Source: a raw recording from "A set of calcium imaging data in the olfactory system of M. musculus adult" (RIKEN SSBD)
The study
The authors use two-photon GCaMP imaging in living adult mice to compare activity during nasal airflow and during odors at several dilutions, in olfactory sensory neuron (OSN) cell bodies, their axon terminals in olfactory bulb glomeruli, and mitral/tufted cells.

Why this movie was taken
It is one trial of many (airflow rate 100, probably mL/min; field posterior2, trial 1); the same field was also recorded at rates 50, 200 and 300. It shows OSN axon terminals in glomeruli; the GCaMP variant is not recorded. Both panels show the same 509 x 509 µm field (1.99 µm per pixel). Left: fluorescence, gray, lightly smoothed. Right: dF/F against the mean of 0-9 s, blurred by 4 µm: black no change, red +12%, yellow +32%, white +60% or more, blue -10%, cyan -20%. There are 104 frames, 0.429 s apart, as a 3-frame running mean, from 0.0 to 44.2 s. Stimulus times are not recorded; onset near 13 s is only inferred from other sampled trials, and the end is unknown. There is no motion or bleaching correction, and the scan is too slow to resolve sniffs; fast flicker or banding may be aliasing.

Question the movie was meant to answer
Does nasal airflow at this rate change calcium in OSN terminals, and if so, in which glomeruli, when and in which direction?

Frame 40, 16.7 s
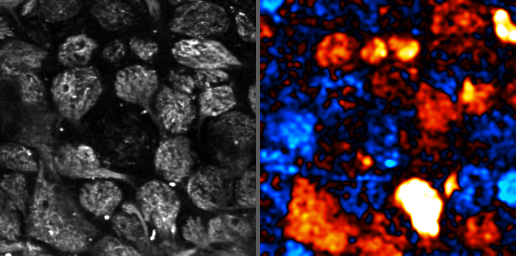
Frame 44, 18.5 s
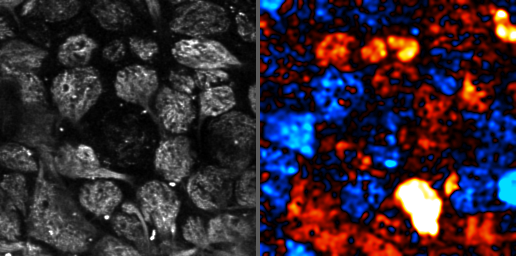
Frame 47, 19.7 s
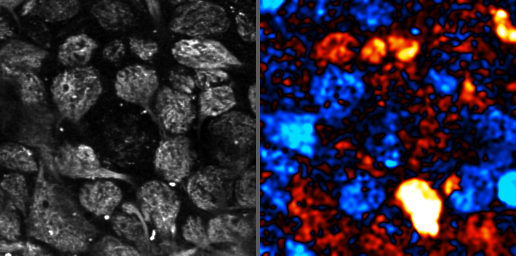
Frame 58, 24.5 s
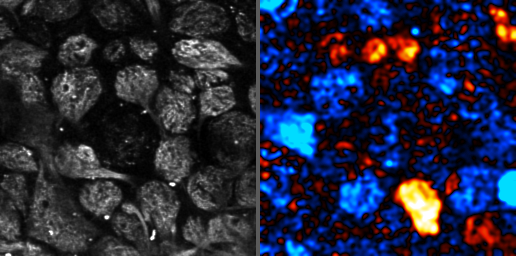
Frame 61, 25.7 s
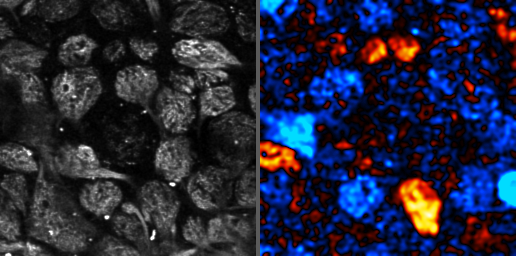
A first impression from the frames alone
A suppressed receptor channel turns on after the stimulus apparently ends and stays on for over 18 s. Seen: terminals sit about 7-8% low from about 16 to 22 s, return to baseline near 24.5 s, reach about 35% by 28 s, and are still about 12% high at 44.2 s. The reversal begins within about a second of the shared drop in other glomeruli. More deeply suppressed glomeruli (round edge glomerulus, hazy patch) do not reverse, so a rebound scaled to suppression depth fits poorly. Known: GCaMP decay alone is too short for this, and other glomeruli clear in seconds. Inference: an off-response of one OSN type, possibly release from inhibition, late-arriving or desorbing odorant, or re-exposure to ambient air. The earlier notes report the same reversal in repeat trials, which makes chance firing unlikely.

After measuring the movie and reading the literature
Smell-nerve endings brighten after airflow seems to stop
In a living mouse, one cluster of smell-nerve endings dimmed while air apparently flowed through the nose and then rose above its resting level near the apparent end of the flow, in 6 of 6 recordings of the same field, although in one of them the rise was weak and the cause is untested.

First, the tests that could not be run. There are no stimulus times, no varied durations, no no-flow or scrubbed-air trials, no matching cell bodies and no drug trials. The cause is therefore untested, and even 'after the stimulus' is an inference, from the strongest neighbour falling fastest at 24.0 s in 6 of 6 movies.

What is seen is firm but narrow: one glomerulus, one field, 6 of 6 movies. The elongated glomerulus at the left edge sits about 11% below rest, starts rising at 24.3 s, reaches about +50%, and is still +17% at the end of the main movie. The five other movies peak at +66, +46, +29, +22 and a weak +9.5%. The first reader's smaller values match the dF/F panel's scale. Two more deeply suppressed glomeruli never overshoot in any of the six, so the reader was right that depth does not predict reversal. Processing could not have created it: the running mean spans about 1.3 s, the surrounding ring stays within 4%, and lateral shift is at most a quarter pixel.

Several measurements do not suit a simple off-response. The brightening is diffuse: mean rises by up to 60% while fine texture keeps its contrast, unlike two of three excited glomeruli. Some of the light may come from out-of-plane fibres, or bright fibres may be silent. At rate 50 the recovery starts during flow. Resting brightness more than doubles across the likely order of trials, and percent peak falls in exactly that order, so rate cannot be separated from history. Deeper troughs tend to go with smaller peaks, opposite to a simple rebound or de-adaptation account.

My best guess, at about 40%, is a tonically active receptor population whose drive is lowered by flow and returns with an overshoot. Later half-rise at higher rates fits, with the confound stated. A late or desorbing odorant is the main rival (about 27%). General release from presynaptic inhibition is unlikely because the other suppressed glomeruli recover later and do not overshoot.

The nearest paper I opened, PMC13066794, shows long inverted OFF responses, including rebound after suppression, in mitral/tufted glomeruli after odors. What is left as possibly new is the same sequence in receptor axons around airflow. The probable source paper, Iwata 2017, could not be read, so it may already show this. Decisive next steps are varied duration, no flow, scrubbed air and cell-body imaging.

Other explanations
1) Late, desorbing or valve-switch odorant or room air reaching one receptor type (about 27%). For: slow plateau, cumulative resting rise. Against: does not itself explain suppression; no test available. 2) Release from presynaptic GABA-B/D2 inhibition (about 10%). Against general release: two deeper-suppressed glomeruli recover later and never overshoot, 6 of 6; a glomerulus-specific version remains. 3) Intrinsic rebound after receptor inhibition (about 10%). Against: long duration; deeper troughs do not give bigger peaks. 4) Out-of-focus light from an active part of the same or an overlying glomerulus or nerve bundle (about 8%). For: diffuse, texture does not scale. Against: sharp border and flat surrounding ring; suggests, at most, that the active fibres lie partly outside the plane. It would still be a biological signal, but not necessarily of the in-plane fibres. 5) Axial shift, bleaching or display artefact (about 2%): ring and lateral shift flat. 6) Fixed-latency delayed response, not OFF (about 3%). 7) Chance firing (under 1%): 6 of 6 time-locked.

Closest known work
Nearest, opened: PMC13066794. Mouse mitral/tufted glomerular dendrites show long, inverted OFF responses after odors, including rebound after suppression. Same: polarity and duration. Differs: odor, output cells; it attributes them probably to bulb circuits, and says mouse sensory activity largely ceases after offset. Left as possibly new: the same sequence in OSN terminals around airflow, in one glomerulus. Also opened: PMC3578271, OFF responses in 3% of responding juxtaglomerular cells and 2% of glomerular regions, duration-controlled, odor, not OSN-specific. PMC6768483, OSN glomeruli and air flow/pressure; dorsal bulb mild suppression; no sustained post-flow rise in passages read. PMC13116878, glomerulus-specific basal activity partly dependent on nasal airflow. PMC8059884, prolonged and suppressive glutamate input. PMC7335155, OSN mixture antagonism. PMC5960692, post-odor calcium in fly ORN axons. PMC5676773 and PMC4826873: no match for rebound/offset terms; abstracts only. Inagaki et al. 2020 not read (named).

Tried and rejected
Rebound scaled to suppression depth: rejected across glomeruli, and not supported across trials. Flow-dose claim: dropped (order, rate and resting brightness are inseparable). Trial-to-trial carry-over of calcium: narrowed; only one consecutive pair was opened (100_1 ends 0.249, 100_2 starts 0.259), other gaps span unopened trials, and 200_2 ends 0.376 while 300_1 starts 0.341. Resting stability elsewhere: not universal; 'pair' and the bright core at x 78-94 also vary, partly a 3-pixel shift in 50_1. A second suppress-then-rise glomerulus (dim dark centre): late +8 to +20%, but F0 about 0.037, SD up to 4%, and +21% during stimulus in 300_1, not claimed. 50_1 rebound tiles elsewhere not trusted, whole field ends +5 to +8%. PROCESSING: the 3-frame running mean (about 1.3 s) blurs onsets by about half a second but cannot make a 20 s event; dF/F normalisation to 0-9 s inflates percent peaks when resting brightness is low; smoothing and the gamma undo affect size, not sign; raw data not available.

